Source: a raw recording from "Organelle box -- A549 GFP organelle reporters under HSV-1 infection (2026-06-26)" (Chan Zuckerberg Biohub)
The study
Live A549 human lung adenocarcinoma cells, each well carrying one GFP-tagged organelle marker, are left uninfected or given mCherry-tagged herpes simplex virus 1 (HSV-1) at MOI 3 and imaged on a spinning-disk confocal.

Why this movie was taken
It is one of 32 infected fields (wells B3, C3) with this marker, alongside 9 uninfected fields (well A3); it was not chosen for what it shows. Top left: GFP-tagged SLC3A2, a plasma membrane marker, as a maximum projection that may not span the cells' whole depth. Top right: label-free phase, one plane. Bottom left: viral mCherry, which fills infected cells, one plane. Bottom right: Hoechst (DNA), one plane. Seven frames, at 0, 3, 6, 9, 12, 15 and 18 h after virus was added; 0.352 µm per pixel. Fluorescence is shown at fixed contrast with gamma 0.7, and the brightest parts can saturate. Bleaching, drift and focus are uncorrected. Cells can move, divide or detach unseen between frames, and fields of one well may overlap.

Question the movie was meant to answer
Over 18 h after virus is added, what, if anything, changes in the plasma membrane marker, cell shape, viral mCherry signal and DNA stain, and when?

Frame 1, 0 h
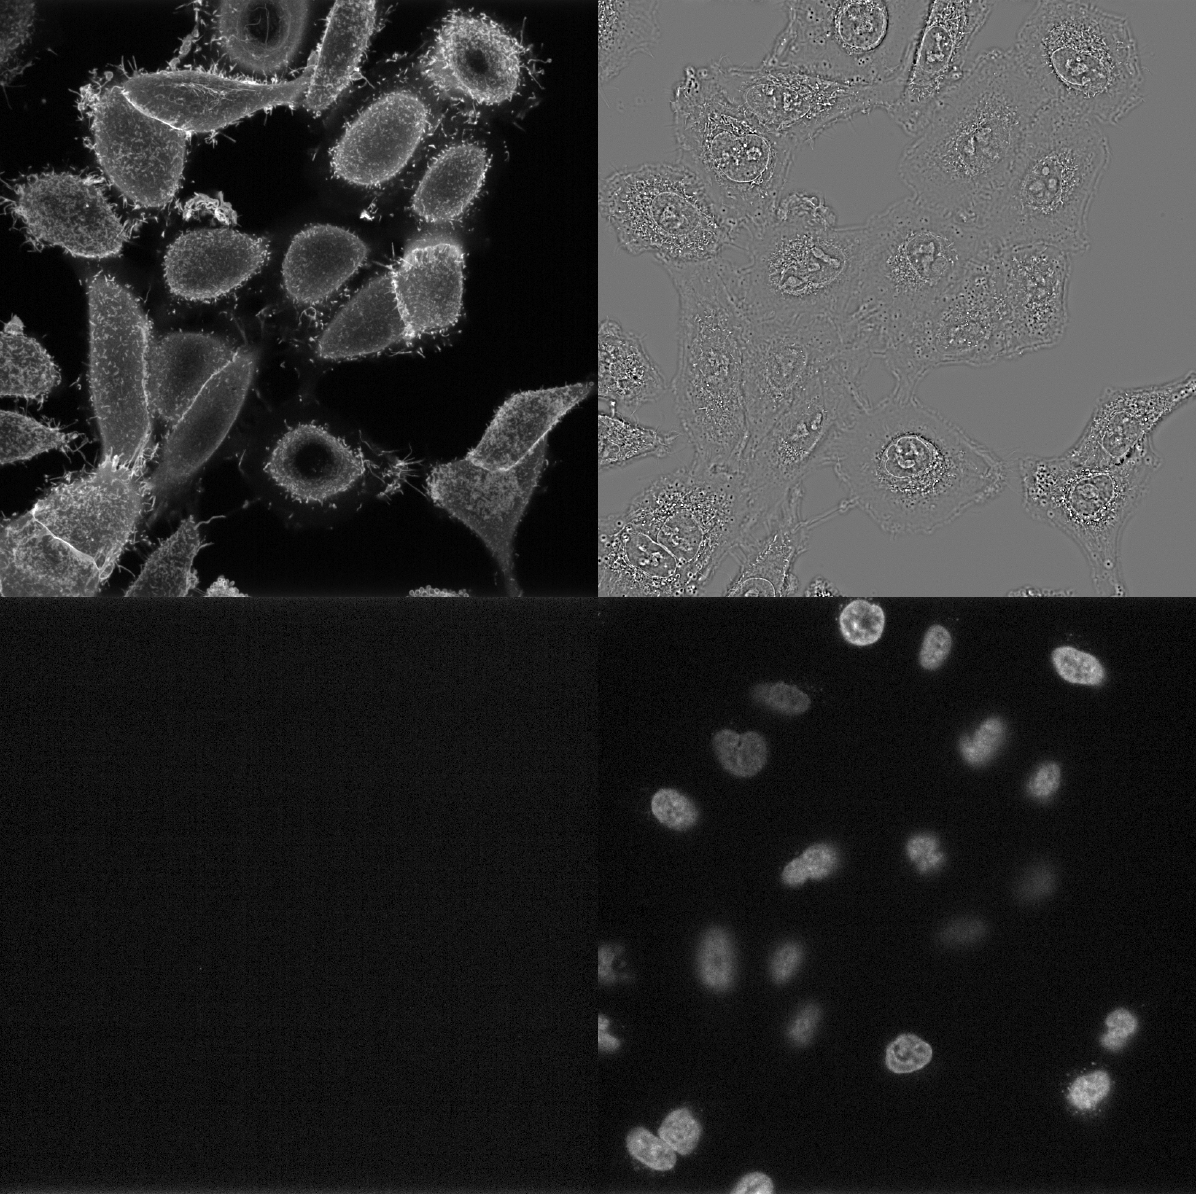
These A549 lung carcinoma cells carry GFP on SLC3A2 (CD98hc), a membrane glycoprotein known to pair with light chains such as LAT1 to exchange amino acids and to associate with β1 integrins. The marker therefore reports the cell surface itself. It picks out short microvillus-like projections over the cell bodies, longer spiky filaments at some margins, and bright seams where neighbours press two membranes together. Phase shows thin lamellae spreading well beyond many of the marked outlines, and a few cells have dark centres, so the projection probably misses both the flattest basal skirts and the tallest domes over nuclei.

The experiment asks what HSV-1 does to this surface. From other work, the virus fuses at the plasma membrane or after endocytosis, sends its DNA into the nucleus, expresses genes in a cascade, replicates in nuclear compartments that push host chromatin aside, and remodels adhesion and the cytoskeleton.

At 0 h the cells look uninfected: no mCherry rises above background, as expected before viral genes are expressed, though particles could already be bound unseen. Cells are adherent and mostly spread; Hoechst shows interphase nuclei with textured chromatin, several indented or lobed, and phase shows prominent nucleoli. That is the baseline.

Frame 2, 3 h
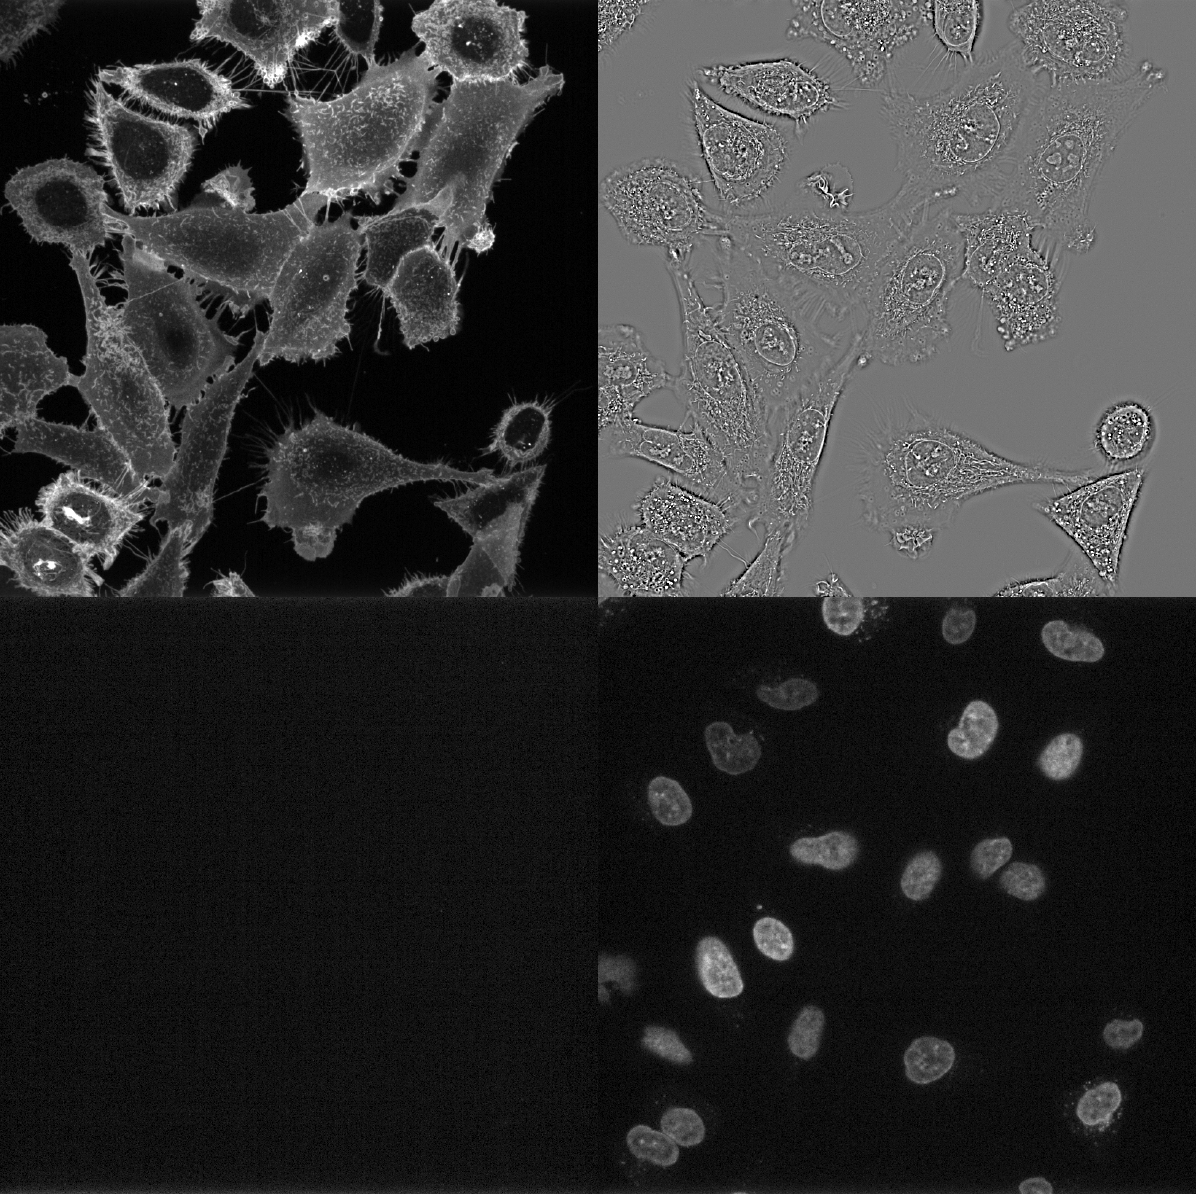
The cells are reorganising their edges and contacts before any viral reporter appears. Several neighbours have pulled apart: the pairs at the upper left, lower left and lower right have lost their straight SLC3A2 seams, and gaps are now spanned by thin marked fibres, probably retraction fibres left as adhesions let go. Phase confirms real shape change. The lone lower cell has swapped its broad round skirt for a long tail, and a cell near its tip has rounded up. Others remain well spread, so this is not general collapse.

The marker now reaches flat margins and leaves more nuclear regions dark, so a lower focal range probably explains much of the apparent gain in cell area and fibres. Two lower-left cells show intense SLC3A2 patches overlying their nuclei, either folded surface or internalised membrane.

Absent mCherry fits the lag before reporter accumulation and does not exclude entry. Nuclei remain interphase without clear chromatin displacement. Uninfected fields stay largely flat in phase at 3 h, apart from mitotic and a few tapered cells, so ordinary A549 motility alone is an unlikely cause. Early infection or the inoculum itself probably starts the contraction, and this movie cannot separate the two.

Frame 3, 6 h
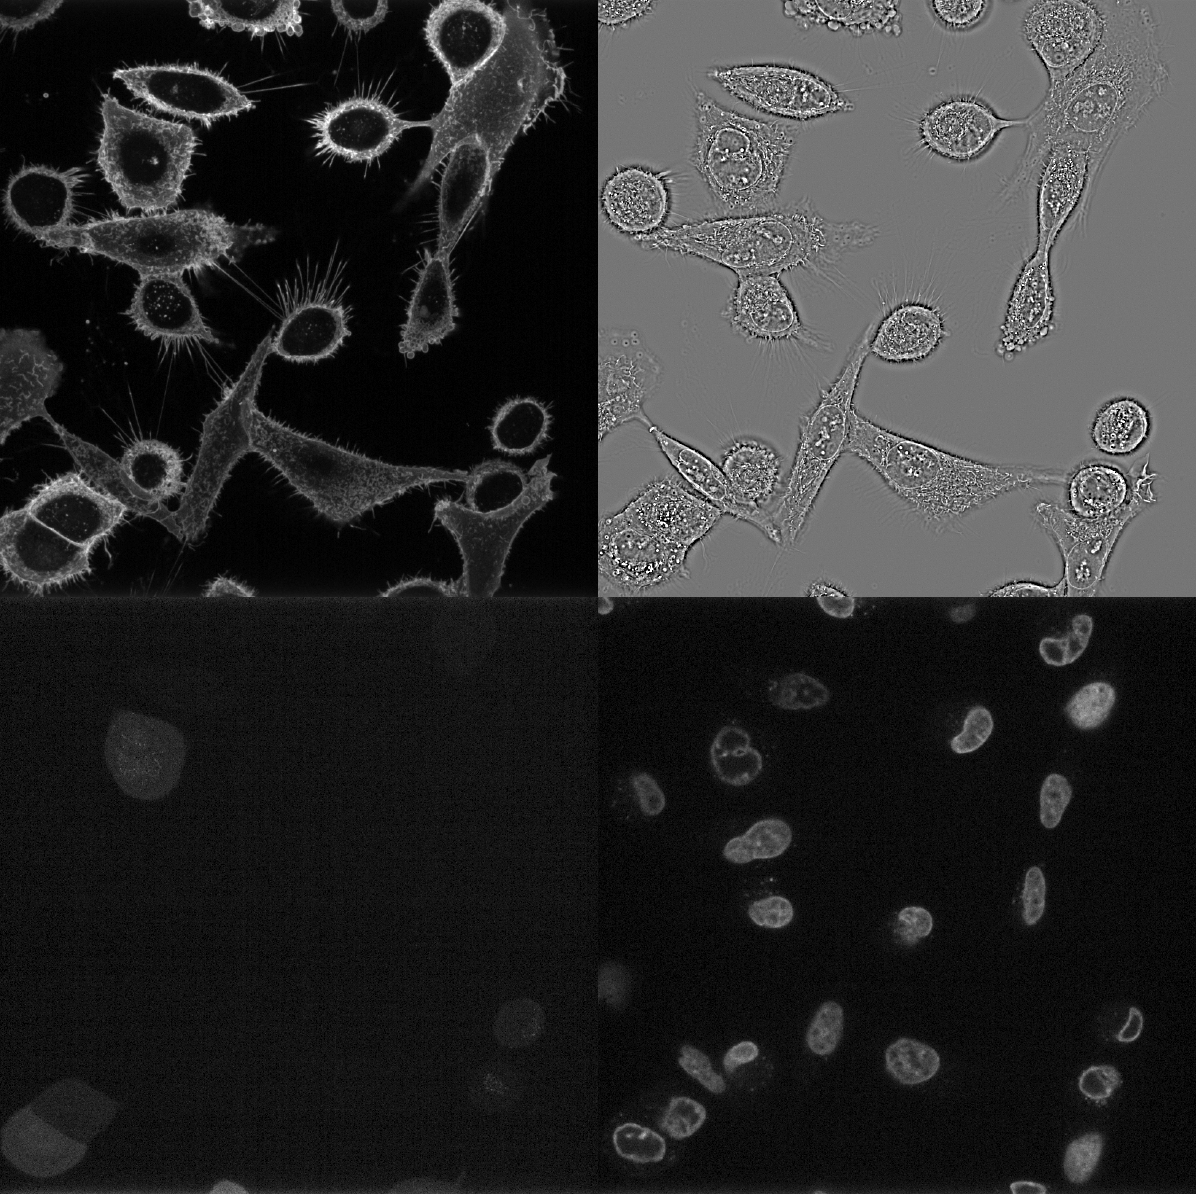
Viral gene expression has become detectable, and in the same cells the nucleus is being remodelled. Faint mCherry now fills the upper-left polygonal cell, the lower-left pair, two rounded cells at lower right and a few others. Several of their nuclei have changed from textured chromatin to Hoechst-bright rims or crescents around dark interiors. This fits replication compartments enlarging and pushing host chromatin to the nuclear edge, though the stain does not show viral DNA itself.

Shape change is broader than the reporter. The central sheet has broken up as cells rounded or narrowed, leaving long SLC3A2-marked retraction fibres; phase confirms the contraction. Several contracted cells lack mCherry while the reporter-positive polygon stays spread, so rounding does not track reporter level. Those cells may be infected but below detection, or stressed otherwise.

The lower-left pair, though mCherry-positive, again shares a straight SLC3A2 seam, so contact loss there was reversible or focus-dependent. Their bright patches are gone. A small cell below the upper-left group shows SLC3A2 puncta, possibly endocytic.

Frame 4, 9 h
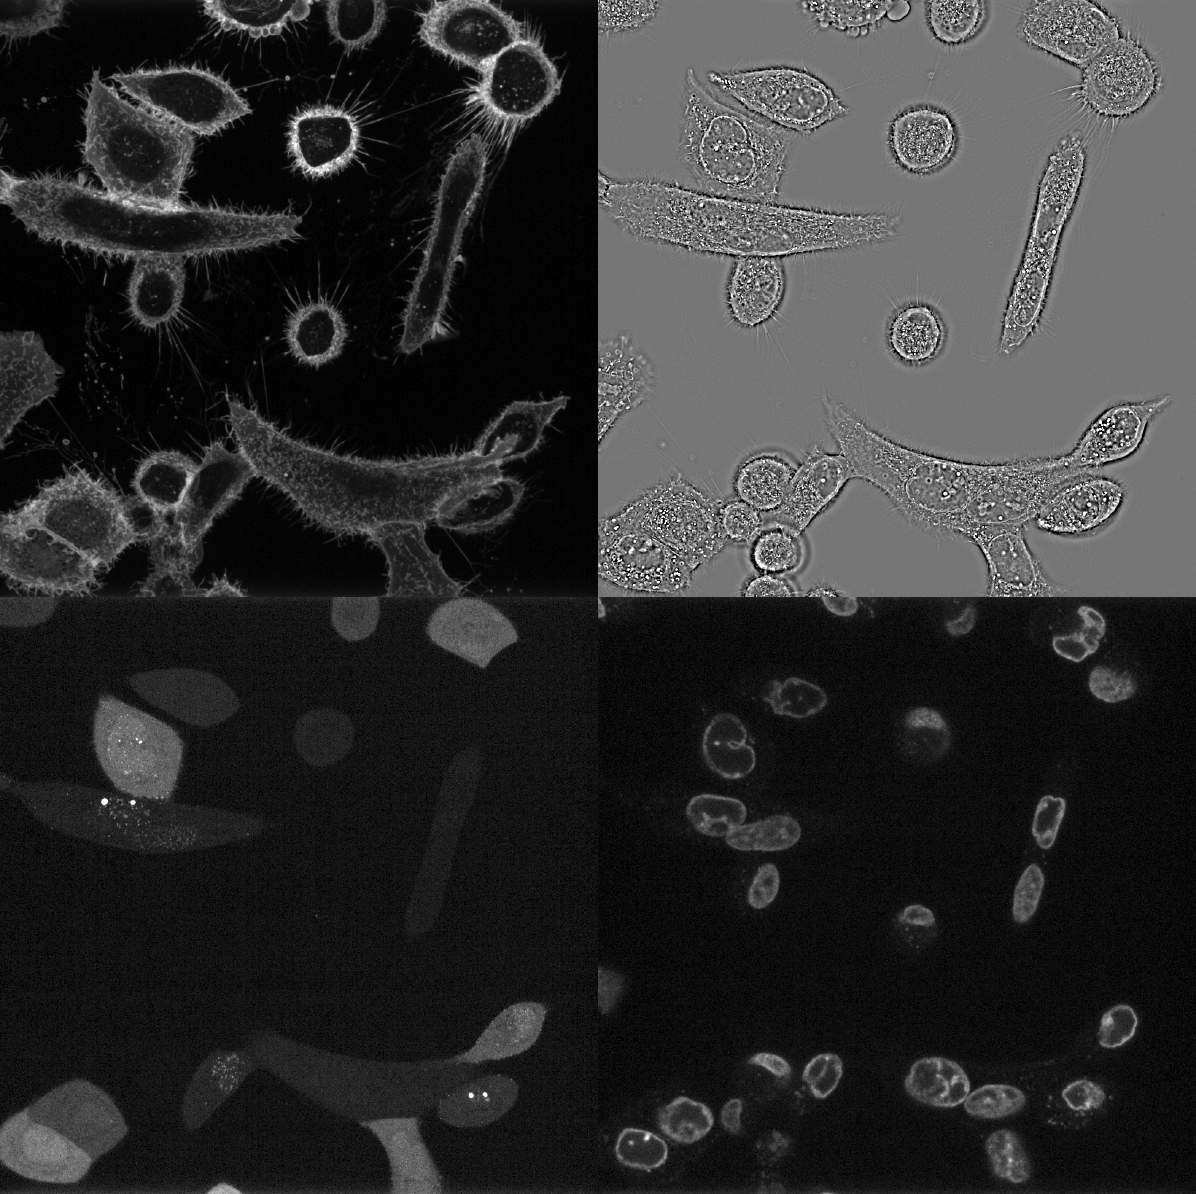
Viral expression is accelerating, and some neighbouring cells now appear to be fusing. The two tapered cells at right, joined by a narrow neck at 6 h, now form one rod with two nuclei, no internal SLC3A2 seam and even, dim mCherry. The long upper-left cell and the large lower cell also contain two nuclei each, but their partners are harder to trace. HSV-1 glycoproteins at the surface can drive such fusion; tight overlap remains possible. The lower-left pair keeps its seam and unequal mCherry, so contact alone does not merge cells.

mCherry has brightened strongly in the polygon and lower-left pair. It now appears in the spindle cell and a rounded cell that lacked it, suggesting some contracted cells were infected below detection; others remain negative. Bright puncta in several cells could be reporter or virion-protein clusters. More nuclei show chromatin rims, consistent with expanding replication compartments.

The broad upper-right cell has rounded up, while SLC3A2-marked fibres and fragments on vacated substrate suggest membrane left behind during retraction.

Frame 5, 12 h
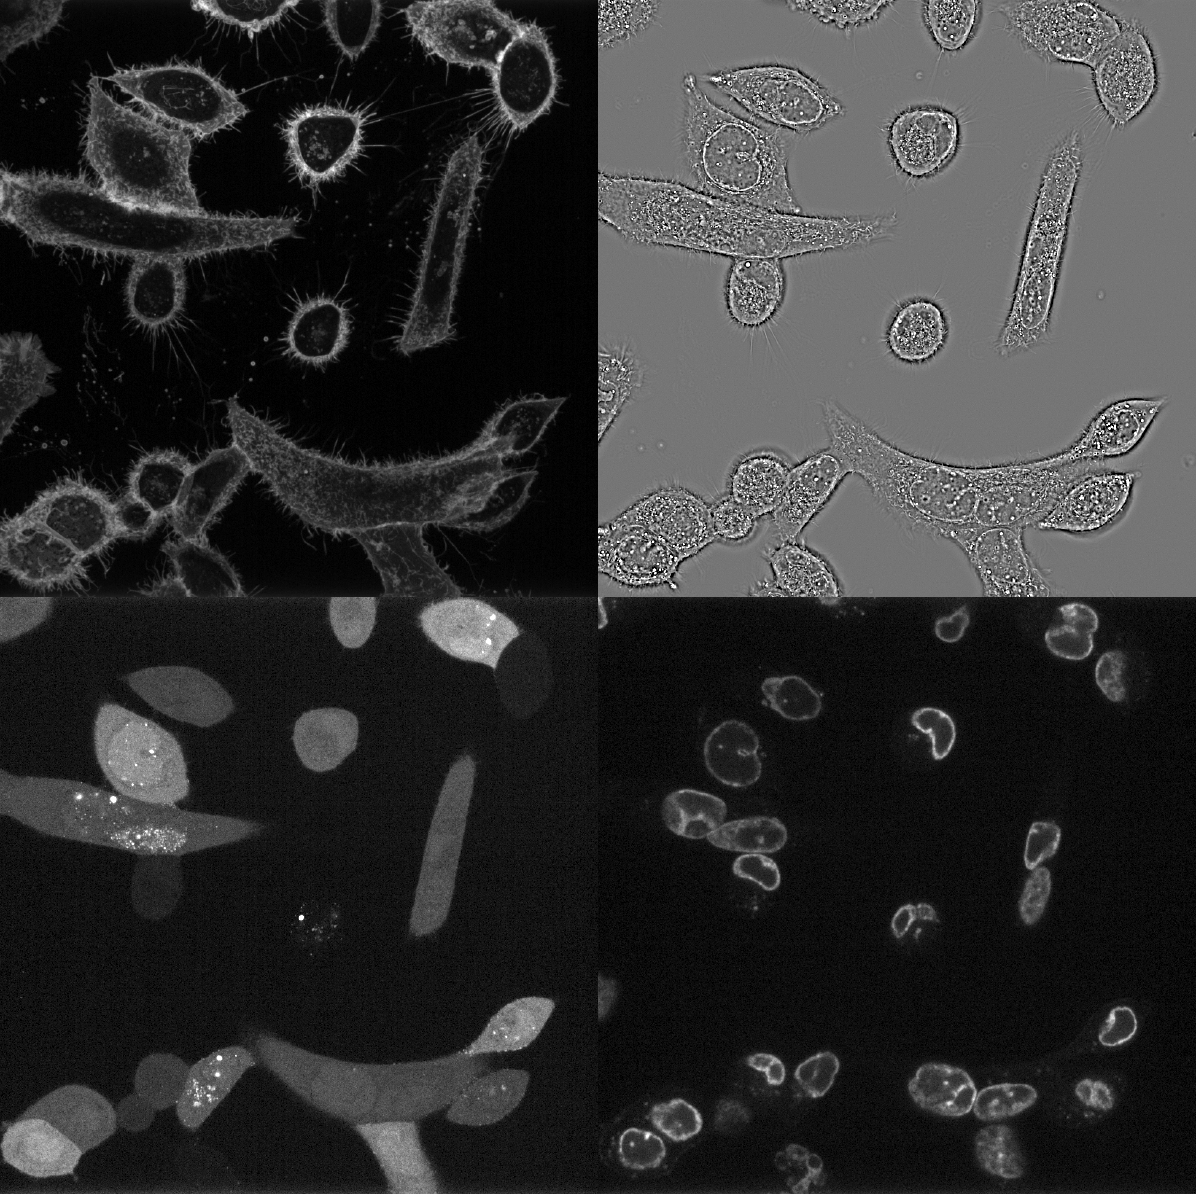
Viral expression is now rising in lagging cells while cell shape largely settles. mCherry rises clearly in the rod, the upper rounded cell and both long binucleate cells. It first becomes detectable, faintly, in the small cell below the upper-left group, two rounded lower-left cells and the right-hand cell of the upper-right pair. The rod brightens evenly around both nuclei, which supports fusion, while the large lower cell keeps sharp mCherry boundaries with brighter neighbours.

Puncta have multiplied, clustering near a nucleus in the long upper-left cell, probably as virion-protein assemblies or reporter aggregates. The isolated central cell has puncta but little diffuse reporter, so captured particles or debris are also possible.

Chromatin rims are sharper and more common, including in newly positive cells. The polygon's nucleus is now a wide, thin-rimmed disc, its outline growing from about 270 to 380 µm² since 9 h, consistent with further compartment growth.

SLC3A2 still outlines every cell, but it is dimming: mean signal over the marked area falls by about a seventh from 9 h although that area is unchanged. Reduced synthesis, internalisation, shedding or focus could contribute. The lower-left pair has contracted with its seam intact, whereas the rounded upper-right cell has elongated, so rounding is partly reversible.

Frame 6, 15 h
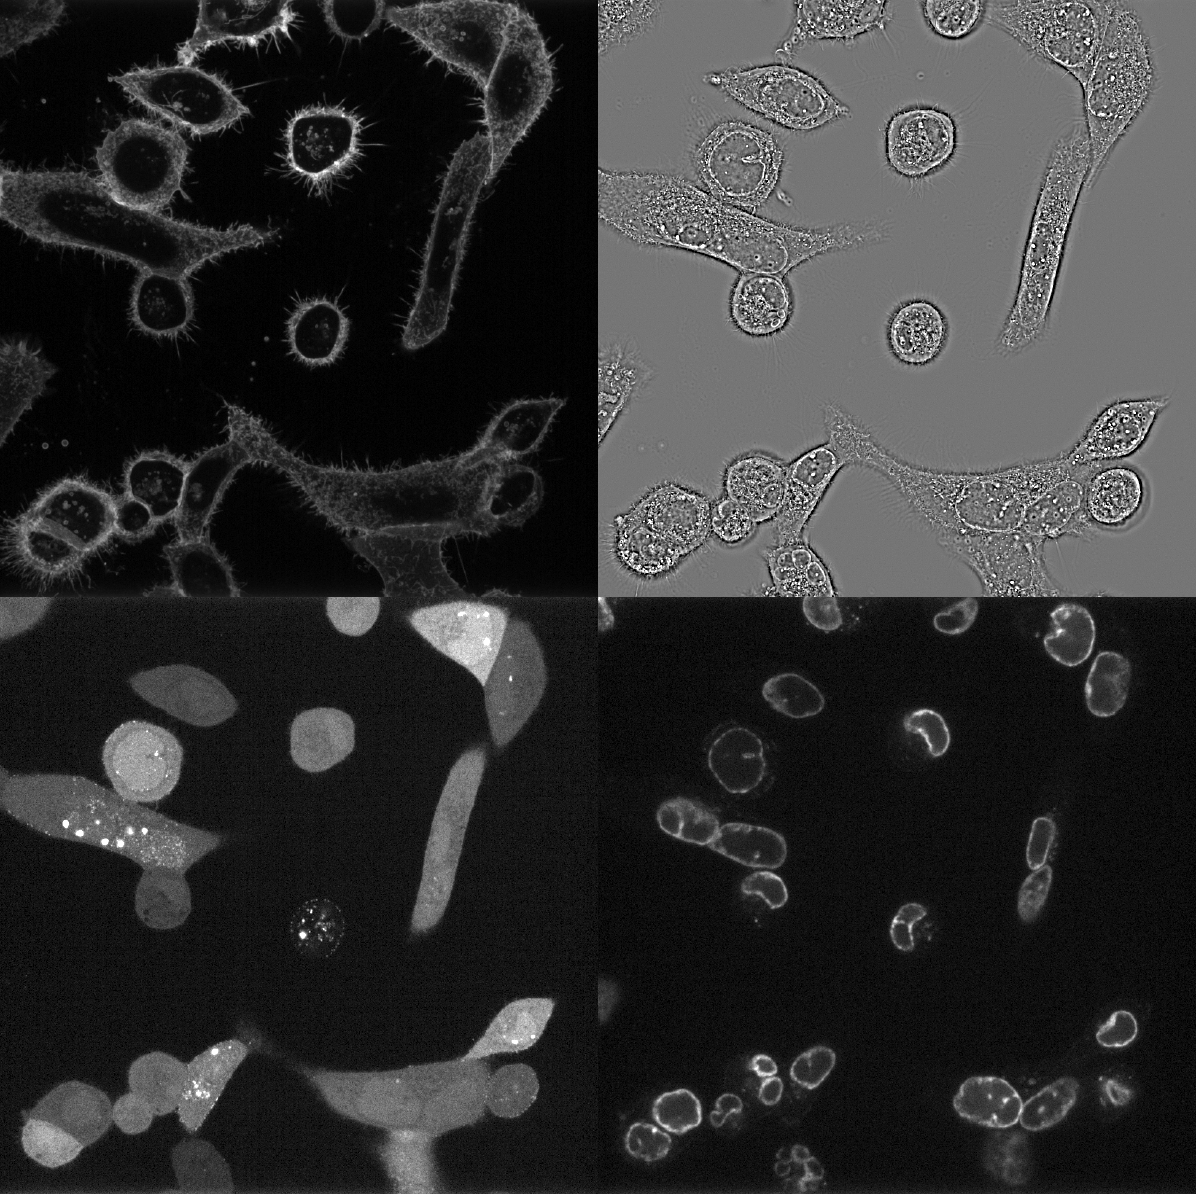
Infection is now well advanced across the field, and cells are still remodelling in opposite directions. The polygon has let go of its corners and become a disc. Its nucleus fills much of the cell, keeping only a thin, infolded Hoechst rim around an mCherry-rich interior. The small cell beside the large lower one has also rounded. The upper-right pair instead has spread along a long SLC3A2 seam while mCherry rises in its right-hand cell, so late infection does not force rounding. That cell has also extended onto the rod's upper end, bringing the two into contact.

mCherry also climbs in the rod, the large lower cell and the lagging rounded cells. The isolated central cell still lacks much diffuse reporter, but its puncta have multiplied and now dot its perimeter. With partitioned, rimmed chromatin, it is probably infected, although particles bound from outside could contribute.

Long fibres around several rounded cells have shortened or vanished, through retraction, breakage or focus. SLC3A2 still outlines every surface but keeps dimming, by about another sixth over the marked area, while patches become more evident inside some rounded outlines. These may be internalised membrane or surface folds.

